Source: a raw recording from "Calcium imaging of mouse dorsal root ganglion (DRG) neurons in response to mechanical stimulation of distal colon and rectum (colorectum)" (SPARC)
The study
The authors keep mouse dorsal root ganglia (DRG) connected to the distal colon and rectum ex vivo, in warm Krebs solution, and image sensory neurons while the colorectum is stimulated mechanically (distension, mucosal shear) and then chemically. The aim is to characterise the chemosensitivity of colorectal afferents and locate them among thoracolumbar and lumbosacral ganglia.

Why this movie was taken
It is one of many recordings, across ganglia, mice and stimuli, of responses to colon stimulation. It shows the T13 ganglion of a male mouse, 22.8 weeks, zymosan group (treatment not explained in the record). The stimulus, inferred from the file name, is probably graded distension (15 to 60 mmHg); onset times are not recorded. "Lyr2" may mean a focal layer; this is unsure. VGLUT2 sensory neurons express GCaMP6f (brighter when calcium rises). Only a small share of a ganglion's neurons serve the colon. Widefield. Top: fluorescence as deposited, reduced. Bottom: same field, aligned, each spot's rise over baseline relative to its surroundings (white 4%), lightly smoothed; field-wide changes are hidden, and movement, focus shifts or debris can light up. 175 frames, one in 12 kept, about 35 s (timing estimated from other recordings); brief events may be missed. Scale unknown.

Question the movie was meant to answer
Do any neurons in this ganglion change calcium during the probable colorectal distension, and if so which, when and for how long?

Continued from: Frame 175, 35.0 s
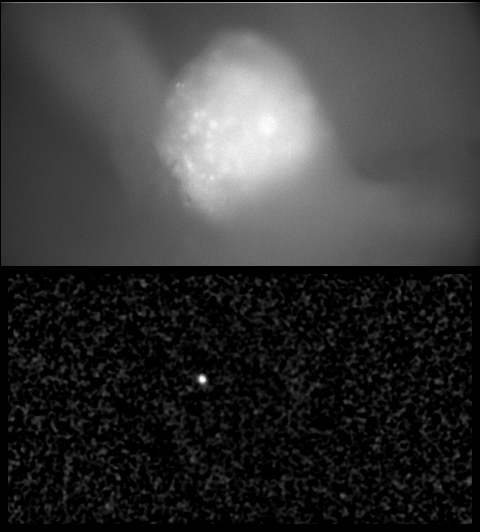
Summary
A T13 ganglion houses sensory cell bodies with axons to body wall and viscera. Spikes reaching a soma open calcium channels, and GCaMP6f reports the rise until calcium is cleared.

Most visible neurons stayed quiet, but two neighbours in the resolved flank, about a soma's width apart, were active. The first was firing at the start, with a second peak near 2.6 s and brief transients near 6.4, 11.3 and 12.6 s. The second rose from about 10.1 s, peaked near 12 s at about 6% over rest and waned unevenly until 18.3 s. It fired again from 18.4 to 21 s, more weakly from about 21.9 to 23.9 s, slightly near 31.2 s, and from 33.5 s to the end. The two overlapped at 11 to 13 s.

The ganglion was pulled toward its outer rim four times, more strongly each time, at about 5.8–10.6, 12.3–17.1, 18.7–23.6 and 25.3–30.3 s. The first two shifts were under a tenth of a soma's width, the last about one soma.

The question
Yes for activity; no consistent response to distension was found. No pressure trace exists, but the pulls probably mark the steps. A repeat distension recording of this ganglion shows them at nearly the same times, and a labelled L6 distension recording shows four 5 s shifts with the same spacing. Mucosal-shear recordings of this ganglion show only one small early shift each. This lab has used 5 s steps of 15, 30, 45 and 60 mmHg (PMC6513768).

Against these times, the second neuron started near the end of step 1, peaked in the gap, faded in step 2, fired twice in step 3, was silent in step 4 and burst 3 s after release. A low-threshold colon afferent would be expected to fire at every step and a high-threshold one at the strongest. Irregular ongoing firing is the simplest reading; a response to wall contraction or unloading remains possible. The first neuron was active before any step. Blurred neurons, and events between kept frames, could be missed.

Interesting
1. One neuron bursts irregularly and falls silent under the strongest pull. Its firing could be ectopic, perhaps promoted by zymosan, or driven from its ending. The repetition is fairly certain, its cause is not. Neither active neuron fired comparably in a shear recording at this focus, but that is a single comparison. In inflamed mice, lidocaine on the nerve silenced spontaneous DRG activity, placing its source in the periphery (PMC11017743). Record unstimulated ganglia from zymosan and control mice, then block conduction: bursts generated in the soma should persist.

2. Two adjacent neurons are active, and overlap for about 2 s. Colonic inflammation increases gap-junction coupling among DRG glia (PMC4602093), so coupling could help, but their time courses differ and most events do not coincide. Confidence in two cells is high, in coupling low. Test a gap-junction blocker and count paired events over longer recordings.

3. Some activity follows release: a small rise about 1 s after the last step and a burst 3 s after. In the repeat recording another neuron switched on near 31 s, just after its last release. Unloading or a rebound contraction might excite some endings. Confidence is low. Repeat steps with pressure and wall movement recorded, and longer tails.

